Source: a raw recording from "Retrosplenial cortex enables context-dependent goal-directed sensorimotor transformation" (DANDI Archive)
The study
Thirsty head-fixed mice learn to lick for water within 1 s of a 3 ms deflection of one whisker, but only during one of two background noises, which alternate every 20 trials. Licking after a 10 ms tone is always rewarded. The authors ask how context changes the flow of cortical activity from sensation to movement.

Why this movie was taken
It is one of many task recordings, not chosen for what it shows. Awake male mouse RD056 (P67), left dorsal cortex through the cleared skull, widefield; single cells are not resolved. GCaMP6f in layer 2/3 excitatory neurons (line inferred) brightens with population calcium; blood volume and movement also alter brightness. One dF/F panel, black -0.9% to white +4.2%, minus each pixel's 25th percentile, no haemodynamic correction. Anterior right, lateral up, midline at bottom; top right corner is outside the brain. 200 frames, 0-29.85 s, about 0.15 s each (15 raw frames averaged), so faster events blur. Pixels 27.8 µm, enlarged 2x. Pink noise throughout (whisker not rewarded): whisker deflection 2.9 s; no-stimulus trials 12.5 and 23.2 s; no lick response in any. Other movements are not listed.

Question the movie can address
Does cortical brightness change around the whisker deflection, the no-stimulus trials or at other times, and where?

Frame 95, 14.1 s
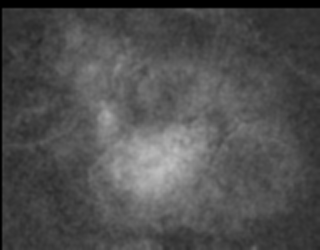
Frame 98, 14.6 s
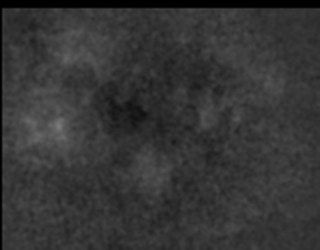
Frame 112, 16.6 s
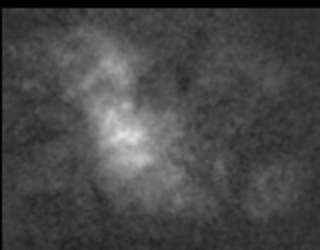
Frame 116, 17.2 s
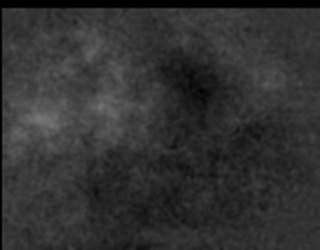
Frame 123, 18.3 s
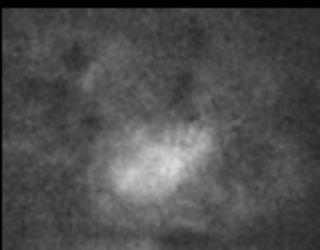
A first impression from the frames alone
Posterior cortex falls silent just before several medial-central bursts. Seen: posterior cortex drops to the display floor at about 13.4-13.7, 18.0 and 27.4 s, and a strong medial-central burst follows within about 0.15-0.6 s (14.1, 18.3, 27.6 s). The 18.0 and 27.4 s pauses largely reverse in about 0.15 s. At 2.5 s posterior cortex is also dark while medial-central cortex is active. The notes describe posterior brightening after bursts, but not this silence as a repeated precursor. Known: blood volume usually changes more slowly. Inference: an inhibitory or corollary signal, a blink or eye movement, or an anti-phase cortical wave may quiet posterior cortex at movement onset. Counterexamples: the 4.2 s low has no burst until about 6.3 s, and the 16.6 and 28.9 s bursts follow posterior activity.

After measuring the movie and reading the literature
Brief visual-cortex dips, not specific burst precursors
In one awake mouse the back of the cortex dimmed sharply at three moments just before or at the start of a burst in the middle of the cortex, but only 4 of 12 detected bursts had such a dip, other areas dipped as reliably, and a second recording of the same mouse did not show the link.

First, what could not be tested or went against a precursor: no movement or eye record is available here; the same mouse's second movie shows no link (posterior p 0.49-0.70); and removing the three seed events abolishes it (p 0.60-0.80).

What is seen: the posterior cortex, probably visual, dims by 1.1-1.4% at 13.65, 18.0 and 27.45 s, at nearly the same place, against frame noise of 0.26%. Two of the three dips precede a burst in medial-central cortex (probably limb or trunk). In the third the burst has already begun in the same 0.15 s frame and vessel edges show movement. Fine-detail measures argue against brain movement for the first two. The GFP clip's fastest fall is half the size (-0.75 against -1.44% in 0.3 s). I infer a drop in layer 2/3 activity, at least at 18.0 s; blood signal was not corrected and the cause is untested.

As a rule it is weak. Four of 12 onsets have a posterior low of 0.6% or more, 33% against 26% expected. Posterior p is 0.05-0.11 at three thresholds, whereas auditory, tongue/jaw motor, anterolateral motor and retrosplenial areas give 0.01-0.04. The area is therefore not special: much of cortex is low before bursts in this clip.

Evidence against my reading: a stricter detector gives posterior p 0.017 over 6 onsets, although five other areas reach 0.01. Starting from lows, posterior p is 0.041, or 0.010 for the three seed lows. RD039 and RD054 give nominal p of 0.02-0.03 at the lowest threshold. In RD039 posterior cortex is lower than most of the reference cortex and stays significant after removing shared signal at two of three thresholds; its highest-threshold onsets do not (0.56). The GFP clip also gives p 0.04 from 3 onsets, showing how little such numbers mean in 30 s.

The best explanation is patchwork fluctuation of awake cortex with shared troughs from which bursts rise, the three vivid cases being selected by eye. Averaging blurs order, and a short excerpt favours coincidence; the baseline subtraction cannot make a dip.

In the passages read, the source paper does not align spontaneous bursts or analyse visual cortex. The nearest opened paper, PMC5883328, reports depolarised limb cortex and hyperpolarised secondary visual cortex with running. PMC10120783 reports slight cortex-wide decreases before spontaneous locomotion, and PMC10506534 reports saccade-suppressed visual neurons. A sub-second posterior lead would be new, but these movies do not establish it.

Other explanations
1. Brief inhibition or corollary signal in visual cortex at movement onset: about 10%. For: fast, localised, same place each time; RD039 partial specificity; stricter-detector p 0.017. Against: not specific in the main movie, absent in the same mouse's second movie. Mechanism and movement are untested: no eye, face or body trace here.
2. Eye movement, blink or pupil change causing individual dips: about 10%. For: place and speed suit visual cortex. Against: untested; would not by itself give a lead over bursts.
3. Haemodynamics or motion as sole cause: about 5%. For: no correction; vessel edges at 27.45 s; the GFP clip has slow posterior lows, and its 3 onsets and 3 lows give nominal p 0.04 and 0.03. Against: fine-detail index 0.082-0.083 at 13.5 and 18.0 s, below the median 0.090; GFP's largest 0.3 s fall is -0.75%, against -1.29 to -2.05% in GCaMP. One GFP clip, another mouse.

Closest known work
PMC5883328 (opened, passages), the nearest: voltage imaging in awake mice; limb sensorimotor cortex depolarises with running, V1 depolarises at onset then hyperpolarises, while secondary visual area LM and barrel cortex only hyperpolarise. Same: opposite signs in limb and some visual areas around movement. Differs: voltage, measured running, slow filters, no sub-second dip before a limb burst.
PMC10120783 (opened, passages): widefield calcium; marginal cortex-wide decreases before spontaneous locomotion, widespread increase at start. Same: weak non-specific low beforehand. Differs: 3-s windows, measured locomotion.
PMC10506534 (opened, passages): 9.4% of visual neurons respond to saccades, 12% of those suppressed. Same: eye movements can lower some visual activity. Differs: single cells.
PMC6544434 (not opened; search abstract): auditory input suppresses V1 in the dark, a sensory route.
What is left as new: only the sub-second posterior lead over bursts, which is not established here.

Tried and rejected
Tests needed and their outcome. (1) Burst-aligned posterior minimum against circular shifts: mixed (p 0.017-0.11). (2) Same test in eight other areas: against specificity. (3) Removing the seed events: effect lost. (4) Same mouse, second movie: absent. (5) GFP: one clip, 3 onsets, inconclusive for timing. (6) Eye/face/body video, calcium-independent excitation in this mouse, all sessions: could not be run.
Shared-signal regression gave main-movie p 0.66-0.76. Posterior minus lateral/anterior cortex gave p 0.95 but is biased because the reference brightens in bursts, so it is not relied on. In the lows-to-rise test anterior and retrosplenial lows give p about 0.01, from only 3-5 lows each; tongue/jaw S1 (0.21) and wS1 (0.07) do worse than posterior. p values are uncorrected and descriptive.
Processing: averaging 15 raw frames (0.15 s) hides the true order at 27.45 s. Subtracting one percentile per pixel cannot create a brief dip. The 30 s excerpt and picking three events by eye could produce the apparent rule. Uncorrected blood signal and movement could contribute.

